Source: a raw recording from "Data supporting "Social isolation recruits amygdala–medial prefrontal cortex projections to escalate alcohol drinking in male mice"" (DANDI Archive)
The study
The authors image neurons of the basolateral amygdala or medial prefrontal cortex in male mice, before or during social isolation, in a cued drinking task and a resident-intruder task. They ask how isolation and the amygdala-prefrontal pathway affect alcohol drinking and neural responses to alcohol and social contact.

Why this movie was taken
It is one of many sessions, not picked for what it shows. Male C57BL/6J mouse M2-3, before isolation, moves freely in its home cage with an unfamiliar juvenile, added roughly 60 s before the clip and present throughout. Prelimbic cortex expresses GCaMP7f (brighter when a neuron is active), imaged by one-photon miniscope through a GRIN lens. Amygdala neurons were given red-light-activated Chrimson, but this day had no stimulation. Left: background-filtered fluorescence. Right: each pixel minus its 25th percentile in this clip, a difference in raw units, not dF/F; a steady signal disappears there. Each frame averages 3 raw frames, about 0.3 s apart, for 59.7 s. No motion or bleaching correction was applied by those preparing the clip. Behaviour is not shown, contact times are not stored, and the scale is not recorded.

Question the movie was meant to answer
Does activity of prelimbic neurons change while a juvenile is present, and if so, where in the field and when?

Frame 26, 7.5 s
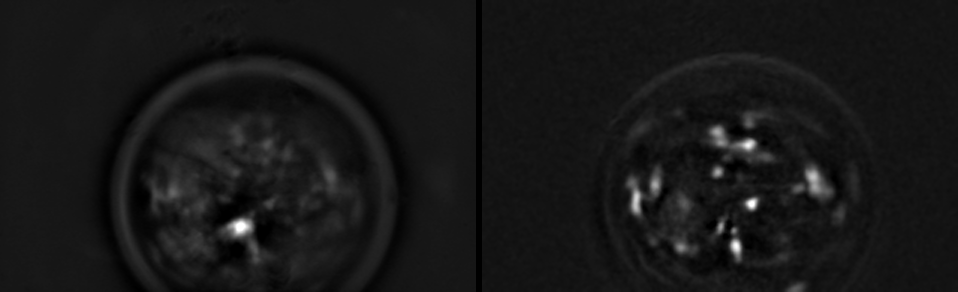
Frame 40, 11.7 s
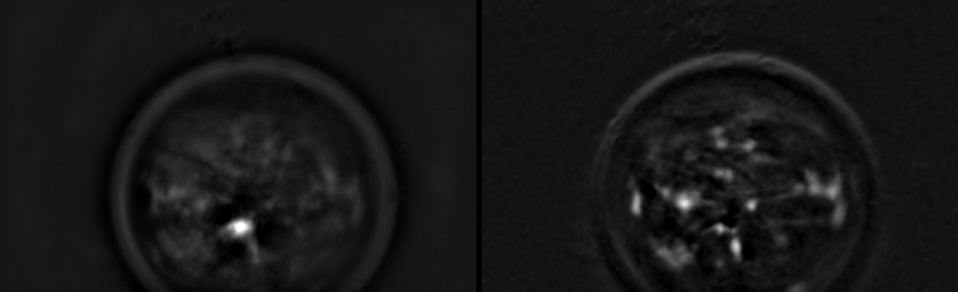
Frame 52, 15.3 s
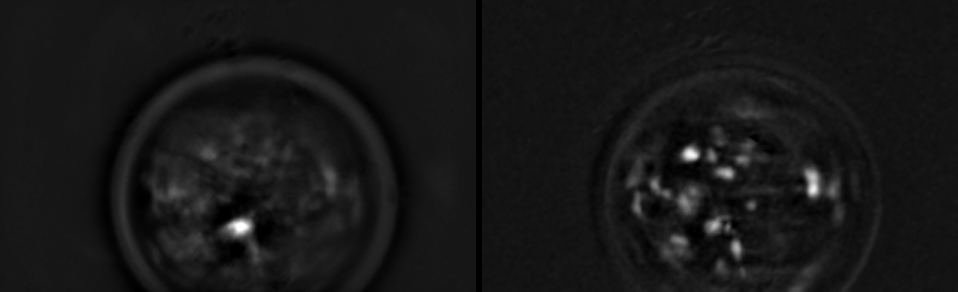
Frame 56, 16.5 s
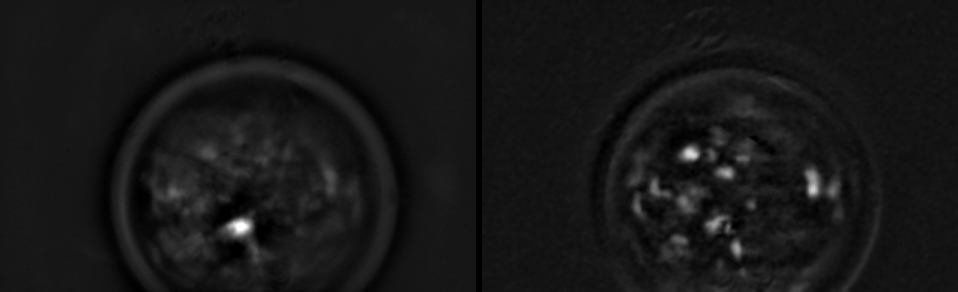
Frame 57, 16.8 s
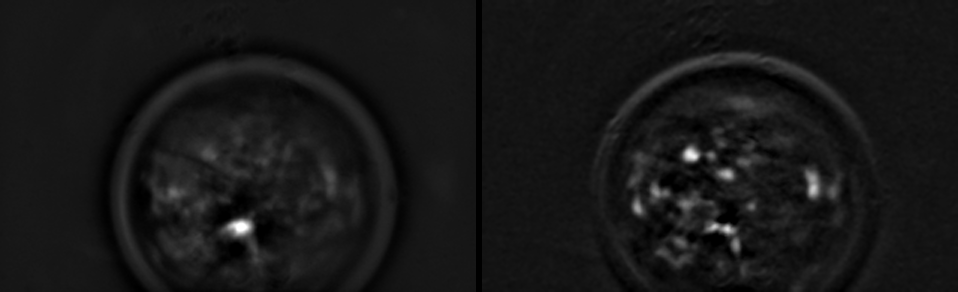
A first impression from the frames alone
Bright somata share one-sided tails pointing the same way, possibly apical dendrites lying in the image plane. Several separate somata, when bright, carry a thin tail that leaves mostly toward the near side: the dominant early soma (1.5-7.5 s), the soma with the curved process (18.6-25.5 s), the upper-rim soma (35-39 s), the middle soma (47-49 s), the lower soma's long line (51-53 s) and the upper band (49-57 s). The tails appear with their own cell and mostly vanish when it is dim. Prelimbic layers stand roughly vertically, so a lens lowered from above can view pyramidal cells side-on, with apical dendrites running toward the midline in the image plane. The shared direction may therefore mark the pial side and allow somatic and dendritic calcium to be compared. Lens aberration stretches signals along the rim and could explain some of the elongation near the top, but less easily a one-sided, curved tail.

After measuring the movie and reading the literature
A few prefrontal cells show leftward branches
In this freely moving mouse, 5 of 40 detected bright spots in prefrontal cortex have a thin tail leaving to the left and none to the right, and one cell's long tail appears to return in a second recording; the tails are probably branches (dendrites) seen side-on, but what they are and which way is toward the brain surface were not tested.

Not testable here: whether image left is the pial side, whether the lines are apical dendrites, and whether this holds beyond four mice. No orientation, histology or cell-type label was available.

A few neurons in this prelimbic field carry a thin process that brightens with the cell body. Of 40 detected peaks, 8 have a significant process after demixing; 5 point left, none right, and about 2 of the 8 are expected by chance. Three of the 8 are near-vertical streaks that fit lens aberration. Of the reader's seven cells, four pass, one barely, and three fail. Without demixing, the middle, early upper and upper-rim somata are not clearly one-sided.

The best case is the soma lit at 51-53 s. It fails the short-range test, but its traced 120 px line follows it at r 0.90 in every quarter, with about an eighth of that amplitude on the mirrored path. A soma at nearly the same position, with nearly the same path, lights up in this mouse's second session (r 0.87). The 18-25 s process follows its soma only near the cell; the blob at its end is mostly independent.

Motion does not explain these: tissue is stable to about 0.1 px and the rim moves across the tails. Band-pass filtering can sharpen a line but not place it on one side; frame averaging cannot draw one. One-photon depth projection could merge neighbours, which remains plausible for the middle and early upper somata.

A shared leftward direction occurs in 2 of 4 mice: M2-3, and M2-1 with 6 of 6 tails left. M1-1 is weak (0 of 0; 1 of 5) and M1-2 absent (0 of 3). Only in the main movie does left clearly beat 'toward the lens centre'; in this mouse's other session the centre fits better. A cruder regression found no left bias in main and a right bias in M1-2.

In-plane neurites of those cells are well supported for two traced somata. Apical dendrites running toward the midline are the natural inference from a 0.5 mm lens 0.4 mm from the midline, but remain inference.

The passages found in the source paper do not describe dendrites. Coupled soma and apical calcium is known (PMC6974354), and dendrite segments in microendoscope data are acknowledged (PMC5871355). This is an ordinary anatomical view, useful as a caution for compact-cell extraction and perhaps for orienting fields. Brightening of the long-line path without its soma at frames 64-74 was not resolved and is not claimed as dendritic activity.

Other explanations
1. Lens aberration: about 10% for the leftward tails as a group, the preferred account of the 3 of 8 near-vertical streaks. Against it for the rest: the long line crosses the middle of the field as one thin curved path; pooled axial alignment with lens radius is -0.08. For it: a toward-centre direction is not excluded in two of the three positive movies.
2. Motion smear: under 3%; tissue moves about 0.1 px and the rim moves across, not along, the tails.
3. Filtering, baseline or averaging: under 5%. The stored movie is band-pass filtered, which darkens flanks and sharpens lines, but a filter is symmetric, while mirrored amplitude is small in the two traced cells. Traced and event measurements used the left panel, not the percentile-subtracted one. Averaging 3 frames blurs 0.3 s and cannot draw a curved line.
4. Several coactive sources merged: one-photon imaging sums over depth, so neighbouring cells can look joined. About 5% for the long line, about 40% for the middle and early upper somata and the distal 18-25 s process (blob r 0.23).
5. Axon or interneuron dendrite: about 15%; not testable here.
6. Direction set by a vessel or fibre tract rather than the pia: about 15%; not testable here.

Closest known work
Nearest opened: PMC6974354 (passages read), coupled calcium in soma, trunk and tuft of layer 5 cells in V1. Same: a process follows its soma. Differs: two-photon, head-fixed, V1, identified dendrites. 
PMC5871355, CNMF-E (passages read): one-photon microendoscope data including prefrontal cortex; acknowledges segments of axons or dendrites in the focal plane (in another example dataset). No shared direction in the passages read. 
PMC12068630 (passages read): GRIN implantation in PrL and elsewhere; nothing on dendrite orientation found. PMC7384547: no match for dendrites. 
PMC12102176 and PMC10153397: found, not opened. Prism imaging of cortical columns and medial prefrontal cortex is recalled from memory only and was not found in the searches. 
LEFT AS NEW: only the shared tail direction in two of four mice with a straight prelimbic lens, which is expected from anatomy.

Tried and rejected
Whole-frame registration gave near-zero motion and was replaced by gradient-based inner and rim estimates (a check failed on a software argument). A simple soma regression, without demixing, showed no significant left bias in main (L-R 0.032, CI -0.035 to 0.103, p 0.40) and a significant right bias in M1-2 (L-R -0.112, p 0.01); the ring was misfitted in main. I replaced it with the demixed line-contrast test, chosen after seeing that result, so the population left bias is method-dependent. I did not vary the radius, threshold or peak-detection settings of that test. Cross-session footprint correlation was modest (r 0.36). A possible soma event without a tail in rec_16131799 (frames 133-142) was rejected because no soma is visible there. In main, the long-line path also brightens at frames 64-74 (contrast 1.30), when the soma trace is nearly flat; an overlapping process or nearby cell is likelier than independent dendritic activity, but this was not resolved. The long-line tail correlates best with the soma when it leads by 2-3 frames (0.93 vs 0.92 at zero lag), too small a difference to interpret.

